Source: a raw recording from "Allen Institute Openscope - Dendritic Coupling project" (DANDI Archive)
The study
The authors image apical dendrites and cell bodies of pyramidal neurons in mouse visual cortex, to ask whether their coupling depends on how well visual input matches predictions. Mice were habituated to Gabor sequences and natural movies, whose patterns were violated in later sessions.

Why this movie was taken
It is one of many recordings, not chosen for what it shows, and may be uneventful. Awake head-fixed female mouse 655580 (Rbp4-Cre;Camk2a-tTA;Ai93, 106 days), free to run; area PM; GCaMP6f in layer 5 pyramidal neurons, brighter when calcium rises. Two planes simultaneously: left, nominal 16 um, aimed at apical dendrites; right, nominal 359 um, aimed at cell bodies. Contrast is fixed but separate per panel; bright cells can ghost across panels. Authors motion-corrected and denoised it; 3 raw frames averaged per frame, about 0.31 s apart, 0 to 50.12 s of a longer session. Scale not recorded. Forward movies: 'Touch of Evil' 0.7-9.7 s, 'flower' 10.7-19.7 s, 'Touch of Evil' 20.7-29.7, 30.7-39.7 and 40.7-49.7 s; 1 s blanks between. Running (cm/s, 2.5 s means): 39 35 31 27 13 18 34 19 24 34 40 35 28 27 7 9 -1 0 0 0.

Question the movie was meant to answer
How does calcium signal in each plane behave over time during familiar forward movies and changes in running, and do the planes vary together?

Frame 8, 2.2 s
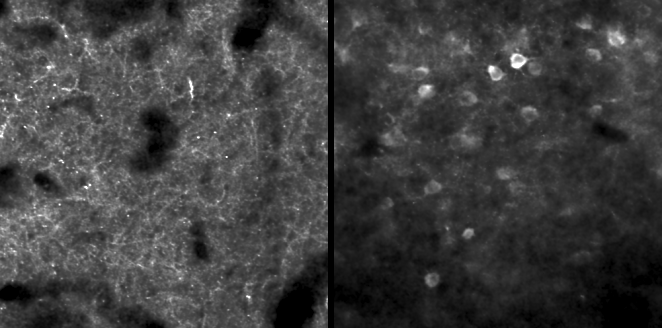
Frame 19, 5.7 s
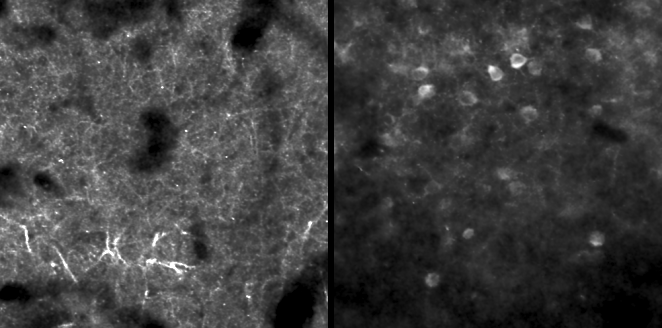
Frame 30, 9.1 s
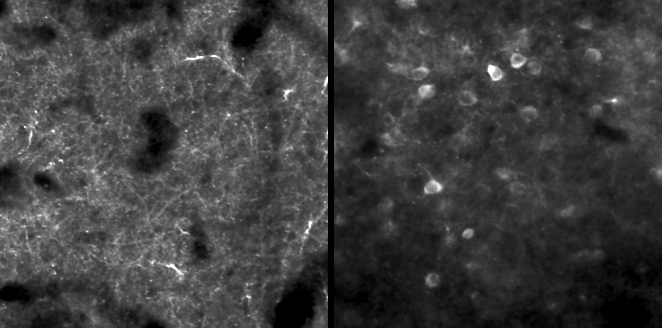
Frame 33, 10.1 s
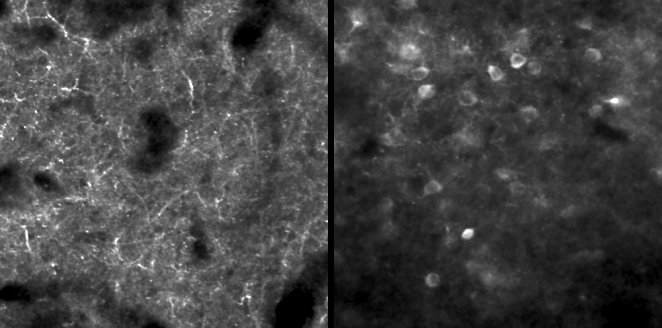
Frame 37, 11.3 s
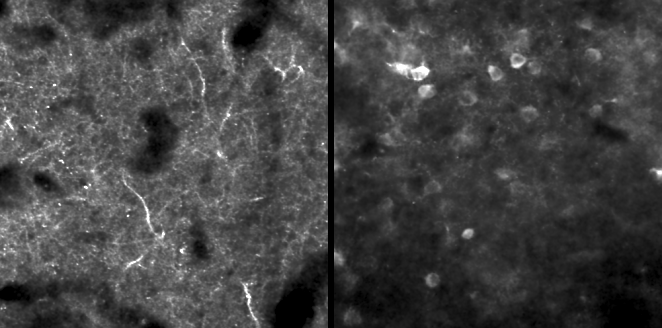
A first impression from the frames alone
Candidate tuft-soma pair: a straight layer 1 segment and one defocused deep neuron are lit in the same frames. Seen: the straight segment is lit at 2.2, 10.1, 21.1 and 44.8 s, and in those four frames the same diffuse deep patch is brighter than in most other frames shown. The two lie at different lateral positions, so a simple ghost between panels is unlikely. The match spans running and rest, and both clip-timed and later periods. Inference: the segment may belong to this neuron's tuft, although other branches also fire at 2.2, 10.1 and 21.1 s and shared drive would look similar. The notes said no soma could be paired, so this is the most testable pairing found.

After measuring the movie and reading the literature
A buried neuron and its surface branches flash together
In one mouse's visual cortex, a blurred deep neuron and a set of thin surface branches lit up together at 5 of 5 clear events, and at 3 of 3 the next day, so the branches very probably belong to that neuron, although the physical link was not traced.

Layer 5 pyramidal neurons send an apical dendrite to layer 1, where it branches into a tuft. In densely labelled cortex imaged at two depths, knowing which tuft belongs to which cell body is the first obstacle to measuring coupling. The first reader proposed one pairing from four still frames. The decisive anatomical test, tracing a trunk in a z-stack, cannot be run here. The activity tests support the pairing.

Segment and blurred deep patch are both bright in frames 8, 33, 68 and 143, with upper-left layer 1 branches the reader had not listed. Over all 160 frames the segment follows those branches at r=0.96 and the patch at r=0.83. All 5 of 5 clear segment events have a patch event and the reverse, including one at 26.5 s that the reader missed; at a looser threshold it is 5 of 6 both ways. No other of 59 deep regions matches more than two, and circular shifts never exceeded three.

Ordinary artefacts fail. There is no meaningful ghost, and removing both panel means leaves r=0.83. The patch decays more slowly than the branches, as reported for soma versus dendrite. Averaging three raw frames hides the order of events but should not create matches across separately stored planes (inferred).

Evidence against is real. The patch region brightens at 36.9 and 40.7 s without the branches, about 10 px to the left, so an overlapping neighbour is likely; the 26.5 s event is probably a mixture. Next day, 3 of 3 patch events have the branches, and the first day's tuft map ranks this patch first of 47 deep regions, but narrowly (0.45 against 0.41); the segment spot alone is clearer (0.76 against 0.27). Yet 3 of 4 branch spots also have one event without the patch, and one spot prefers another cell. Four days later the tuft is not visible, and the single weak patch event decides nothing.

Across three movies of this mouse, layer 1 signals correlate best with deep signals displaced down or down-right, nearly flat in one other mouse. A dendritic tilt would explain this; it is untested.

I conclude, at about 0.85, that these branches are one neuron's tuft and the patch its soma or perisomatic region: one neuron, eight paired events. The behaviour is known: Francioni et al. (PMC6974354) found correlated tuft branches with almost all tuft events seen in the soma. No paper on this dandiset was found. What is new is one PM example recovered by activity in dense labelling.

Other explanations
1. Two or more neurons with shared stimulus, running or ensemble drive (about 0.10). For: other cells fire at the same times (at 26.5 s the ROIs near (445,66) and (472,277) also rise); next day 3 of 4 branch spots have one event without the patch, at frames 120, 96 and 106, and for spot (90,46) another deep cell correlates better (0.66 against 0.46, patch ranks third). Those frames differ between spots, so crossing branches of other cells are likely, but this is inferred. Against: 5 of 5 matching with next-best ROI 2 of 5, no constant clip phase (1.5, 0.4, 5.8 and 4.1 s into 'Touch of Evil', once in a blank), four events during running and one at rest, survival of panel-mean removal, next-day recurrence.

2. Crosstalk (about 0.01). Against: different lateral positions and ghost slopes of 0.002, -0.03 and 0.04. A zero-offset peak is visible in the field-wide offset maps, so the measurement detects crosstalk where it probably exists.

3. Motion or focus shift (<0.01). Against: compact, branch-shaped increments.

4. The deep patch is an out-of-focus trunk or basal dendrite of the same neuron rather than its soma (about 0.1, a variant inside the main explanation). Not excluded; the pairing would still hold.

5. Selection by the reader from 4 still frames. Against: the unlisted 26.5 s event and the fixed-template next-day test.

6. Averaging, denoising or excerpting. The 3-frame averages (0.31 s) can merge events up to about a frame apart and hide their order, and denoising may smear in time. The planes are separate files, so neither should create repeated matches across planes; this is inferred, raw data were not checked. The excerpt is 480 of 37455 raw frames, so the long-run match rate is unknown.

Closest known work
Nearest: PMC6974354 (opened; Francioni et al. 2019). Same: layer 5 tuft branches of one cell correlate at r~0.92; almost all tuft events are also seen in the soma; somatic transients are slower; coupling independent of locomotion and visual stimulation. Differs: V1, sparse labelling, post-hoc reconstruction, compartments 170 um apart at a time; here PM, dense Rbp4 labelling, planes nominally 343 um apart, pairing by activity only. Left as new: one PM example recovered in dense labelling and seen again next day.

Beaulieu-Laroche et al. 2019 (cited inside PMC6974354, not opened): trunk and soma highly correlated in V1 with GCaMP6f.

PMC10860604 (passages read): same programme, somata and dendrites recorded in separate neurons; no pairing.

PMC10192216 (passages read): dataset descriptor, ROIs tracked over days; no soma-tuft pairing in the passages read.

PMC13537764 (passages read): tufts and somata of frontal layer 5 neurons; no pairing of a tuft with its soma in the passages read.

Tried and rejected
Crosstalk ghost: measured, essentially absent for this pair.

Second deep cell at (470,233), faintly common to the four frames: r with segment 0.36, own events elsewhere, rejected.

Patch events without the segment (36.9, 40.7 s): first looked like refutation; footprints displaced about 10 px, so treated as a neighbour.

Correlation alone as proof: rejected, because unrelated-looking pairs sharing few large events reach r=0.92; event matching was used instead.

Fixed segment mask on the next day: r=0.14, because the spot sits about 15 px lower and another, larger process crosses the mask at frame 3. The re-placed spot gives r=0.76, but was placed after seeing the correlation map; the fixed-template test was then run and agrees narrowly.

Random-triplet pixel null on the next day: 810 pixels against mostly below 200, but one triplet gave 858, so not relied on.

Template in rec_15984874: r=0.03, rank 28 of 41, no events; map score 0.02 against a maximum of 0.17 for other ROIs.

A single common offset vector: the maps show a broad cluster, so only direction is claimed.

